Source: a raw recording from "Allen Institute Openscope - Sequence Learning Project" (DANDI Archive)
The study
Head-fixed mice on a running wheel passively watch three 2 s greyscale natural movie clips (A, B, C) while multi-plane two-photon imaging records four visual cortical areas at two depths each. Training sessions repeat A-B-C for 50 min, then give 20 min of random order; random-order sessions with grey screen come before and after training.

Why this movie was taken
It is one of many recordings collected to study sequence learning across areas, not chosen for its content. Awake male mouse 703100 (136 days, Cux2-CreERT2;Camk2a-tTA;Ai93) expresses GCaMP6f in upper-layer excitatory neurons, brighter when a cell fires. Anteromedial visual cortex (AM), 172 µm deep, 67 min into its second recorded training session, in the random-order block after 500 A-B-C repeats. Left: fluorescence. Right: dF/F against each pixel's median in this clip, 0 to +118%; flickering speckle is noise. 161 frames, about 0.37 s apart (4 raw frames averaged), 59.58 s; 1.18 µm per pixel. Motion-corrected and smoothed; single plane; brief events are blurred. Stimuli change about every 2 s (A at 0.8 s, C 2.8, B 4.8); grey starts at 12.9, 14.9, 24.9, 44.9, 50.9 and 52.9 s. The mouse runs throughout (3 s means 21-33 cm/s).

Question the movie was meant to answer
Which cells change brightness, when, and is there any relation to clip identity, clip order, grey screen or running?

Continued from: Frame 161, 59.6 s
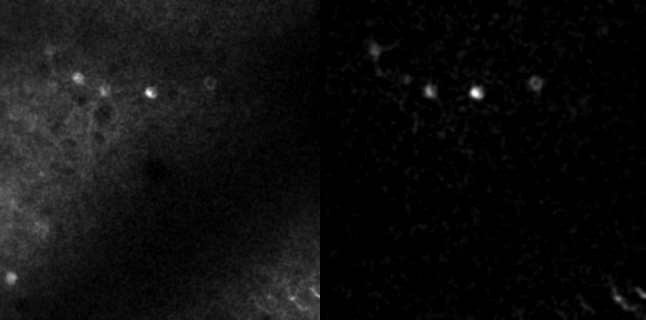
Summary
Layer 2/3 excitatory neurons in AM fire sparsely, and many fire at set moments of particular clips. Clip A calls up an ordered group in all nine showings: a neuron at the edge of the vessel shadow at about 0.3 s (very variable in strength), a ring-shaped cell and two partners at 0.6-1.0 s, and in some showings other cells at 1.7-2.1 s. C calls up a small soma at about 1 s and an elongated one at about 1.8 s, in most showings; B calls up an upper-edge cell and then a far-corner cell. A left-edge cell fires at all four changes from a clip to grey. Other neurons burst less predictably. The bottom-edge neuron dominated early (0.4-11.2 s) and burst again at 32.8, 48.4, 51.8, 53.2 and 56.6 s. The large blurred body burst repeatedly in clips and grey, lighting its dendrites each time it rose. The strongest event began at about 51.0 s: the lower cell of the opening pair filled its soma and branches by 51.4 s, then decayed until 58.8 s. Nothing in the surrounding neuropil shows that depth shifts caused these events, though a very small one cannot be excluded.

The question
Largely answered for clip identity. The ring-shaped cell responded in 9 of 9 A clips and in none of 22 other slots. Of 62 active sites, 26 (some in the same cell or its dendrites) differed across A, B, C and grey beyond chance. The same field a week later still held this cell, which responded in 8 of 8 A clips there. Order is barely tested: the ring-shaped cell responded about equally after A, B, C or grey, and the shadow-edge neuron's variable strength did not follow the preceding clip, but most transitions occur once or twice. Grey onset drives the left-edge cell (4 of 4 here, about 3 of 4 a week later), while other grey-period bursts have no clear trigger. Activity did not clearly follow running, which varied too little to test modulation.

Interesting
1. A's cells fire in sequence, so the population marks time within the clip. V1 neurons likewise fire in brief, precisely timed episodes during natural movies (PMC8397750). Stimulus-driven tuning is very likely; whether training strengthened it is unknown. Comparing the same cells before and after training, with frames reordered or A cut short, would test this.

2. Dendrites around the blurred body light while its soma is rising and go dark within a sample or two, whereas the soma takes seconds. Back-propagating spikes opening calcium channels (shown in slices of layer 2/3 cells, PMC8979587), with fast clearance from thin branches, are likely. The same mechanism could explain the neuron at 51.0 s, whose branches darkened just as its soma began to decline. Faster imaging with somatic recording would test it.

3. Decay is largely a property of the cell. The brightest somata fade with time constants of about 1-2 s on most of their bursts, while most dim cells take 0.2-0.5 s. Abundant indicator buffering calcium is a plausible cause, but one fainter cell is also slow. Cell-attached recording against baseline brightness would separate buffering from tapered firing.

